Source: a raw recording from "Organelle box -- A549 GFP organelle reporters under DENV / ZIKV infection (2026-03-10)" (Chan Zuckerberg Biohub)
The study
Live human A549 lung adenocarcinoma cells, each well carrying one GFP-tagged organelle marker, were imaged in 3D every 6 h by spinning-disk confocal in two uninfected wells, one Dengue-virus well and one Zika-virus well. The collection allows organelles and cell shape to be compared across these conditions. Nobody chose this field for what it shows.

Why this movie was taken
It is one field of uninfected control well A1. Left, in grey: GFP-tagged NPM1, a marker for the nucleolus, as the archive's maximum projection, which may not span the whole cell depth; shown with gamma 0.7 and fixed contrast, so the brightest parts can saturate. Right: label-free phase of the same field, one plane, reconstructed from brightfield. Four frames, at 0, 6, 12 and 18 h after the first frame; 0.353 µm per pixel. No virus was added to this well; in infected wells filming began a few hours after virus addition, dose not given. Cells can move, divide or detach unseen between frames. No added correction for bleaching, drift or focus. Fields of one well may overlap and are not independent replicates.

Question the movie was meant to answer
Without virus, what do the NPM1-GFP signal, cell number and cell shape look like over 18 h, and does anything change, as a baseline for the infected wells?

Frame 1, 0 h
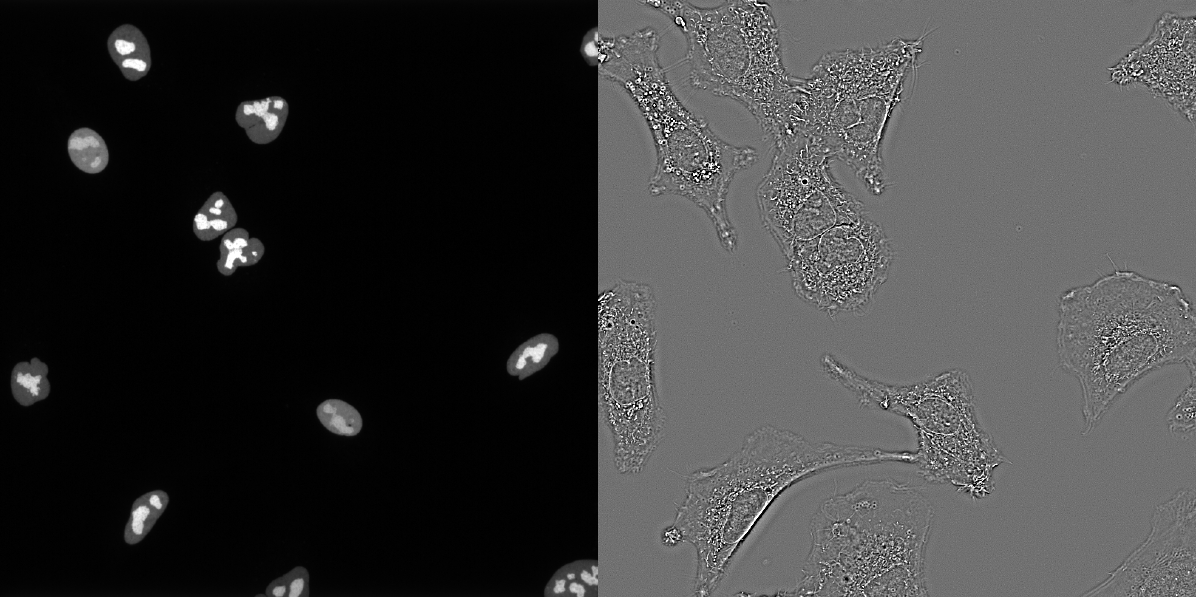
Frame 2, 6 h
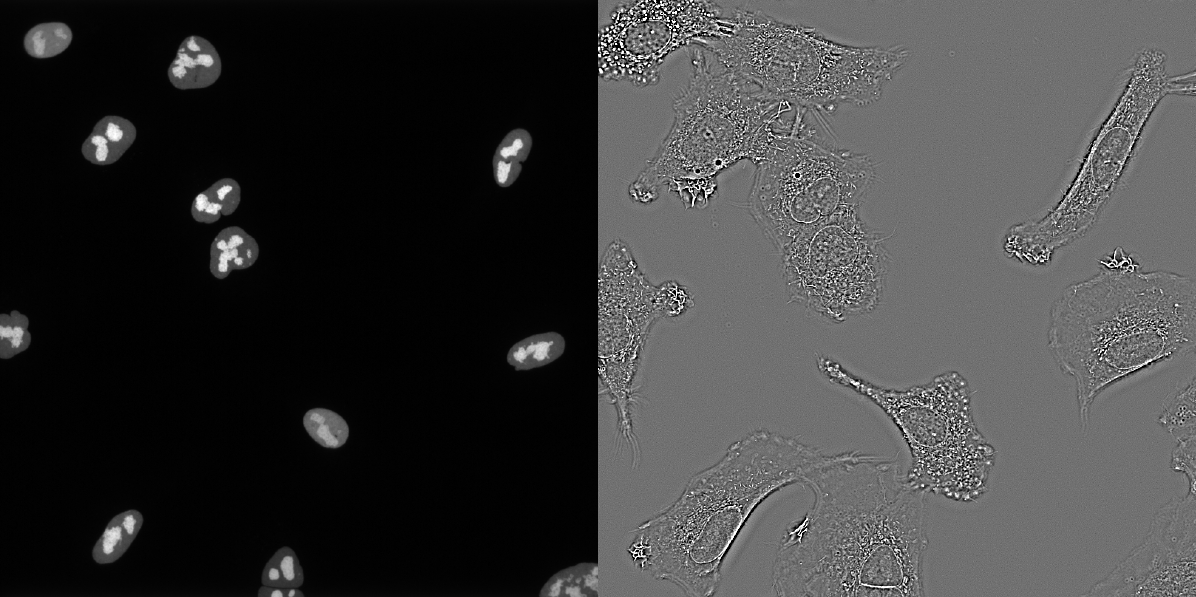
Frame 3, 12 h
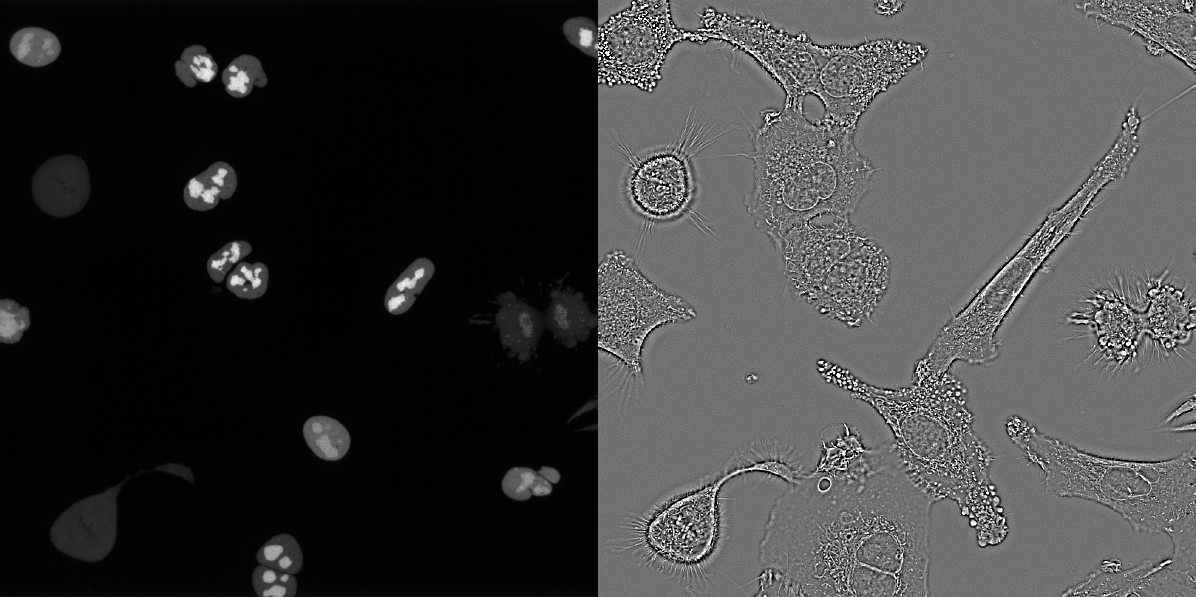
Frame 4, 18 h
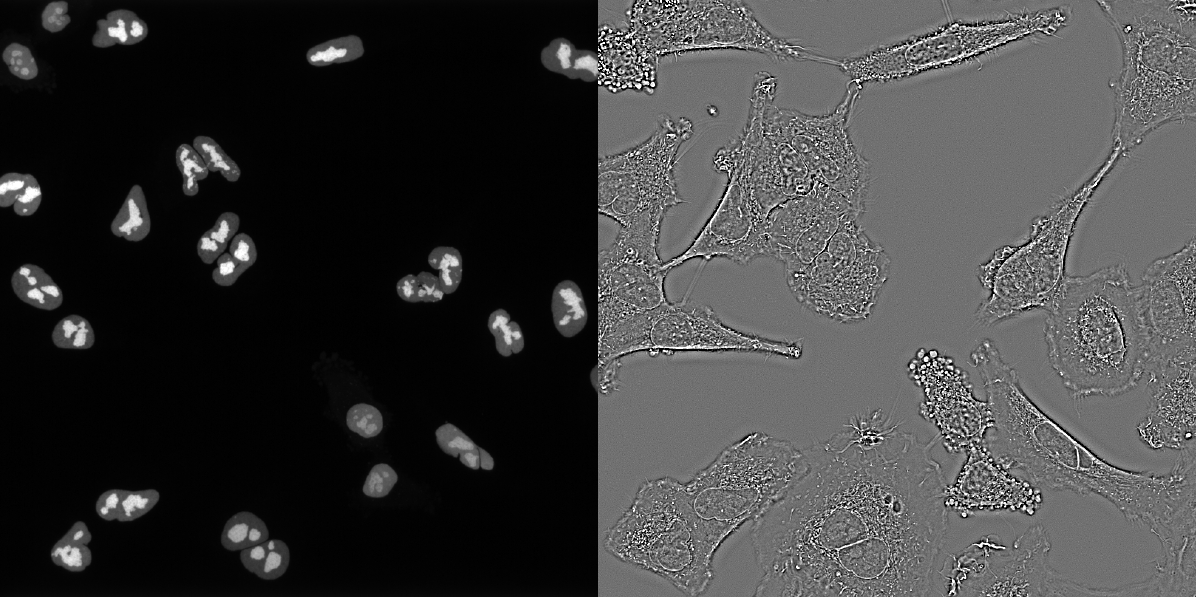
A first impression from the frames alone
The two original dispersed-NPM1 lineages are also the most granular, blebbing cells. In all four frames, the two lineages with high nucleoplasmic NPM1 lie in cells with dense granules over much of the body. From 6 h their margins also bleb strongly, and at 18 h the central pair sits in compact, heavily blebbed cells. Most bright-nucleolus cells are flat and smoother, although some have local blebs. The notes linked granules to the upper-left cell only, as a tracking aid. If the link holds, the dispersed class is a whole-cell state, such as chronic mild stress, high contractility or a divergent subclone, and not just poor joining of the tagged protein to nucleoli. The third dispersed nucleus, seen on the right at 12 and 18 h, lies in a smooth, flat cell, so the link is two of three lineages and could be chance.

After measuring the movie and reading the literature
Strongly blebbing cells are often low-NPM1-partition cells
In six fields of a lung-cancer cell line, 5 of about 6 strongly bubbling (blebbing) cell families had unusually weak concentration of a tagged protein in the nucleolus, but most such cells did not bleb strongly and the count is too small to rule out chance.

Limits first. Cause could not be tested: no stain, tag genotype or clone marker exists. Blind scoring by lineage over all 32 uninfected fields could not be run. Within the main field the texture test is null (p=0.40), and across six fields it fails without uninfected2_5 (p=0.15).

NPM1 normally concentrates in nucleoli. Here most nuclei do so strongly, while two lineages, at the upper left and below the centre, stay at nucleolus/nucleoplasm ratios of 1.7-2.0. The reader said they are the most granular, blebbing cells in all four frames. That holds from 6 h, not at 0 h: texture ranks are 7 and 8 of 11, then 1 and 2 of 14 twice, then 1-4 of 26 for the likely daughters. Blebs are plain from 6 h. The third low-ratio lineage is among the smoothest. By 18 h the daughters hold cytoplasmic NPM1, so they recently divided and some blebbing then is ordinary.

In six fields the ratio has two peaks (96 nuclei at 1.6-2.2, 5 at 2.5-3.1, 222 at 4-5.5). In shuffled phase crops, strong blebbing was scored in 3/20 low-ratio v 0/65 high-ratio cells at 0 h and 7/25 v 1/70 at 12 h; dense grains were biased likewise. I had seen the fields already, and relatives are counted as separate cells. Collapsed by position these are about 6 strong-bleb lineages, 5 of them low-ratio (about 2.0 expected); without the discovery field, 4 of 5, p about 0.06. Exceptions run both ways: a high-ratio strong blebber in ZIKV_8, and 18 of 25 low-ratio cells without strong blebbing. Two of five other movies show no texture link.

Could the imaging make it? The phase panel is one plane, and a height/focus proxy removes about a third of the texture effect. The GFP projection may miss depth and so under-report nucleoli, but low-ratio nuclei also have brighter nucleoplasm (median 0.229 v 0.159), which missing depth would not give. Saturation would narrow the gap. Sampling every 6 h hides divisions, and six of the archive's 56 fields were seen.

Seen: an association of strong blebbing with low partition in these cells. Untested: inheritance, subclone origin, stress, contractility. A defining whole-cell state is unsupported. The nearest opened paper, PMC5133708, reports acute stress-induced NPM1 dispersal without blebbing in the passages read; PMC10778383 reports heterogeneous blebbing without nucleoli. Only their co-occurrence in untreated A549 cells is left as possibly new (searches).

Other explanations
Chance or clonal sampling (about 45-50%): about 6 strong-bleb lineages in all, p about 0.06 without the discovery field, and texture p=0.15 without uninfected2_5, where low-ratio cells lie in probable clonal clusters. Against: low-ratio strong blebbers in 4 of 6 fields and both uninfected wells.
Focus or cell height (a contributor; about 15% as whole cause): phase is one plane and tall cells give more contrast; the proxy removes a third of the effect. Against: it does not make discrete beads, and high-ratio cells that bleb mildly keep about 5 (main top pair, 5.0-5.2).
Division-related blebbing (much of 18 h; about 10% overall): cytoplasmic GFP. Against: both lineages bleb at 6 and 12 h, before their apparent division.
Chronic nucleolar stress (about 10%): NPM1 dispersal is a known stress response. Against: low-ratio cells divide, keep nucleoli and are often smooth; stress itself was not measured.
GFP projection, saturation or gamma (under 5%): see full report. These overlap, so the figures do not sum to 100.

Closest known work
Nearest opened: PMC5133708 (passages read): EGFP-NPM1 disperses to the nucleoplasm within minutes of oxidative and other stresses. Same: raised nucleoplasmic, lowered nucleolar NPM1. Differs: acute and induced; no blebbing or standing subpopulation in the passages read.
PMC10778383 (passages read): only some HT1080 cells of one culture bleb, following vimentin distribution. Same: heterogeneous blebbing in one line. Differs: induced by an Arp2/3 inhibitor; no nucleolar readout in the passages read.
PMC13663732 (abstract only, not opened): tyrosine phosphomimics disrupt NPM1 pentamers and nucleolar integration; no cell-shape link in the abstract.
PMC11855057 (abstract only, not opened): A549 subclones differ in drug resistance and EMT; no NPM1 in the abstract.
Left as possibly new: only the co-occurrence of steady low NPM1-GFP partition with strong blebbing or grains in untreated A549 cells, on about 6 strong-bleb lineages. Not found in open titles and abstracts searched.

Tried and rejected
Withdrawn on re-check: an earlier '7 of 8 lineages' count (p=0.001, and 5 of 6, p=0.016). It included a DENV_14 blebbing cell whose individual ratio I never read out and the main tailed cell, which scored only mild at 12 h; the narrower count is 5 of about 6. Also corrected: the ratio histogram counts.
LoG bead counts along the rim and the 'coarse bead' fraction had zero medians even for plainly blebbing cells, so failed the positive control. Pooled nucleus-level correlation of ratio with texture: main rho -0.07, p=0.57; DENV_14 +0.09, p=0.40; uninfected1_11 +0.20, p=0.10 (opposite sign); uninfected2_14 -0.31, uninfected2_5 -0.54, ZIKV_8 -0.27. High-ratio cells are also among the top textures (uninfected1_11 4.77 and 5.20, DENV_14 6.26). Infection as cause: the pattern is in uninfected wells. Automatic links required similar ratios, so they cannot prove class stability. Apoptotic cells excluded by eye.

